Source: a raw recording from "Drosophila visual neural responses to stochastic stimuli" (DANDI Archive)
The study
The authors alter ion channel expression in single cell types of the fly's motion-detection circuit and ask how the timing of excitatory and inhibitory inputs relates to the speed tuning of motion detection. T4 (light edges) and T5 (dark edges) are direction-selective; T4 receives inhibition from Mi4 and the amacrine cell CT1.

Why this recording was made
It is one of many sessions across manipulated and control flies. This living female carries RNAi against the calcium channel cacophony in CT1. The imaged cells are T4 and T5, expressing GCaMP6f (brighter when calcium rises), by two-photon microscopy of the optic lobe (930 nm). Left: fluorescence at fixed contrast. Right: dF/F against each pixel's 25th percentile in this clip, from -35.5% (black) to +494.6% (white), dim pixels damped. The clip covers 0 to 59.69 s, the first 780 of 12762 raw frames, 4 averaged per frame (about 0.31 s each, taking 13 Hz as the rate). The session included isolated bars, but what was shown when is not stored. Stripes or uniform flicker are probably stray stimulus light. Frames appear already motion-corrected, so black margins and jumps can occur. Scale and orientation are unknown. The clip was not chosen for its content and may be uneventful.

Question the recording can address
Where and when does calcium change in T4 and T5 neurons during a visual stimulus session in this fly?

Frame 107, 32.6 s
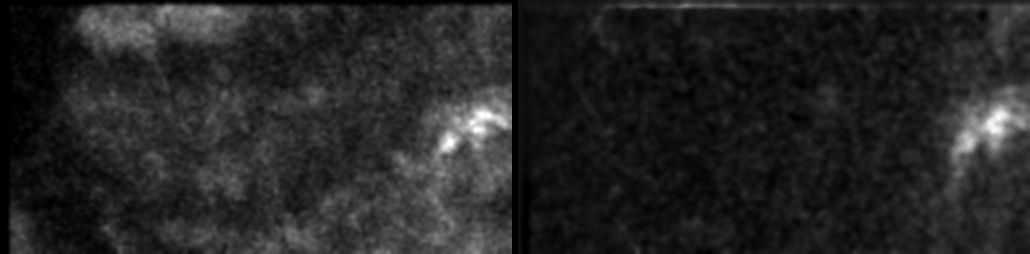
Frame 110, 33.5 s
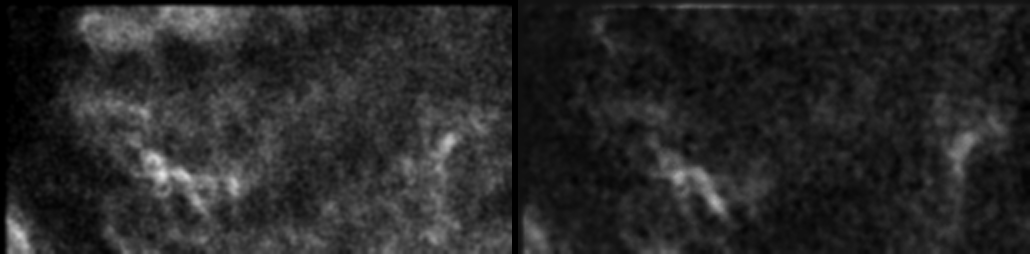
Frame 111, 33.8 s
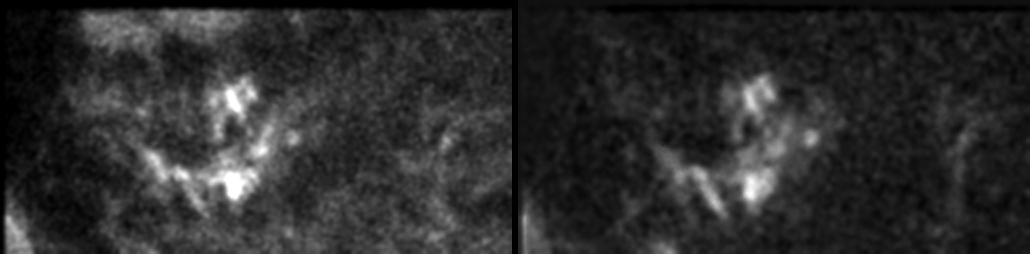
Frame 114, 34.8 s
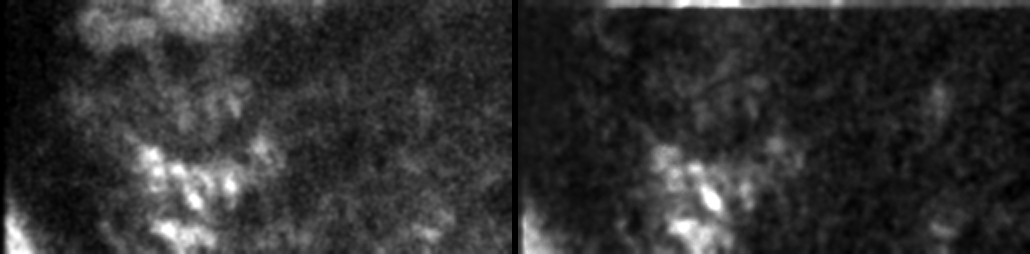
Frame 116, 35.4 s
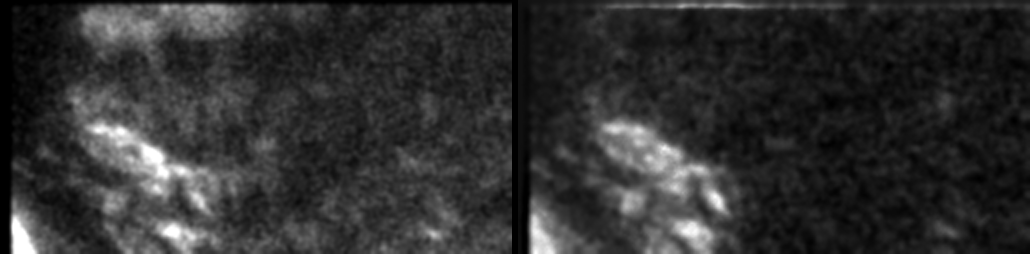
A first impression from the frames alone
Neighbouring processes keep opposite long tails: the patch after waves with falling light, the oblique segment after a wave with rising light. Seen in frames: a rounded patch stays raised with the segment dark at 27-29 s and again at 51-55 s, after waves when the corner tissue was quiet and background light fell. From 34.8 to 45.8 s the oblique segment stays raised while the patch beside it fades earlier. The two shapes differ in the close-ups, so this is not one process decaying each time. Both can respond transiently in the same wave (9.5, 57.8 s), so the difference lies mainly in the tail. Established: T4 prefers light edges and T5 dark edges, and their terminals share lobula plate layers. Inference: adjacent ON- and OFF-driven terminals may each hold a luminance-dependent sustained signal, which is unexpected in cells usually described as transient motion detectors. The notes treated these tails as one recurring process.

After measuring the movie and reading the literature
Neighbouring fly motion-neuron patches stay active differently
Two touching patches of fly motion-detecting neurons stay active on different schedules: one was raised late in both dark periods and in one of two light periods, the other late in one of two light periods only, so they are not simple opposites.

Three tests the claim needs could not be run: the full session, alignment to a stimulus log, and T4-only or T5-only labelling. The tests that could be run went against it.

The first reader saw two touching processes in a CT1-RNAi fly with opposite long calcium tails, a patch in the dark and a segment in the light. They are separate structures with different timing. The patch is at 1.29 and 0.98 dF/F in the two dark windows while the segment is at 0.03 and 0.01; at 40-43 s the segment is at 2.52 and the patch at 1.07. Image shifts of up to 2 px change neither by more than 0.09, and unregistered frames agree. Averaging four frames cannot create tails of seconds, but the short excerpt holds only two complete light and two dark periods.

The opposition fails. All three patch sub-ROIs are late-active in both dark periods and in one of two light periods; the segment is late-active in one of two light periods. The patch's half-decay is longer after the second light wave (3.7 s) than in the dark (1.8 and 2.8 s), and the segment's was 0.9 s after one light wave and 8.9 s after the other. In both dark periods the patch's activity is a renewed rise about 3 s after the wave began, not a tail. A luminance signal should track the light; neither does.

What differs between the two light periods is wave order: position and peak time correlate at +0.86, then -0.91. The sign reverses in six of six flies, with both correlations significant in four. I infer oppositely moving edges. Direction or history could therefore decide whether the segment lingers, but with one event each way this is untested. In this fly the dark waves showed no significant order, which speaks against a simple sweeping dark edge there.

The other movies give no support beyond chance. One CT1-RNAi fly has two close light-late/dark-late pairs, against 1.54 expected (P = 0.47); four movies have none. Late spots occur in three of three CT1-RNAi clips and one of three controls, too few for a genotype claim.

The nearest paper opened, PMC13211874, separates T4 and T5 terminals by edge polarity and direction, so differing neighbours are expected. Sustained signals in inputs are also known. The source paper could not be read beyond its abstract.

My best reading is distinct or mixed T4/T5 processes answering different stimulus parts (about 55%). Unexplained is the segment's plateau of about 7 s, when the median half-decay is 0.62 s and only 5 of 114 events exceed 3 s.

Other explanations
1. Opposite luminance-dependent sustained signals in the two terminals (the reader's reading): about 5%. For: segment 0.01-0.03 in 2 of 2 dark windows while the patch is raised; one other dark-late spot group near (226, 88-114) in main. Against: patch late-active in 1 of 2 light periods; segment in only 1 of 2; segment at 0.13 at 17-22 s with the light still on; patch at 0.16 by 30.8 s with darkness continuing.
2. Long calcium elevation after strong activation, possibly from weakened CT1 inhibition: about 20%. For: the segment's plateau follows its largest peak (5.0 dF/F). Against: renewed dark rises of the patch; long events in controls too (8 of 85 in 2947; 7 of 174 in 2614, which moves a lot).
3. Spontaneous, or non-T4/T5, activity, or unlogged stimulus features: about 18%. For: late onsets in steady light near 20 s in both other CT1-RNAi flies. Against: the patch's second rise starts about 3 s after the dark wave begins in 2 of 2 dark periods.
4. Motion, focus or display: about 2%. Against: a check controls; neighbours change in opposite senses. A focus change is not fully excluded if the two lie at different depths.

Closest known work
Nearest opened: PMC13211874 (passages read). Same: ON and OFF edges in four directions are used to separate single T4 and T5 axon terminals, so neighbours differing in polarity and direction are expected; silencing GABAergic C2 makes Mi1 ON responses decay slowly. Differs: different manipulation; no multi-second T4/T5 tails in the passages read. Left as new: only the multi-second, neighbour-specific persistence in one fly.
PMC8371135 (passages read): Tm9, a major T5 input that also feeds CT1, has sustained responses to OFF flashes. Differs: an input, not T4/T5.
PMC8967382 (passages read): L1 and L3 carry sustained luminance-dependent components. Differs: first-order cells.
PMC6917495 (passages read): T5 fast depolarisation with persistent offset hyperpolarisation. Differs: voltage and opposite sign.
PMC5582866 (abstract only): T4 prefers ON, T5 OFF, each with four directional subtypes.

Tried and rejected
Displacement and registration as cause: rejected. Stray light added to ROIs: background varies by about 40-80 raw units against ROI rises of several hundred. One process decaying each time: rejected by maps.
Averaging, projection, excerpting: 4-frame averaging (0.31 s) cannot make tails of seconds, and a single plane is shown, not a depth projection, though optical blur may mix processes. The 60 s excerpt (780 of 12762 raw frames) leaves two complete light and two dark periods, so any polarity 'rule' could be produced by excerpting.
A change of structure inside the patch: spatial correlations between all nine windows 0.82-0.98; suggestive only. NMF mixed components and is not used for numbers. Opposite neighbouring spots elsewhere: 2 pairs in 3203, chance 1.54, P = 0.47. Repeatability: in main 0 of 4 light-only late ROIs repeat in both light periods, and 1 of 2 dark-only in both dark periods. Genotype: 3 of 3 against 1 of 3 with late spots, half-decay medians 0.62 s in five movies and 0.92 s in one control; no claim.
Not runnable here: all 12762 frames, alignment to a stimulus log, T4-only and T5-only drivers.

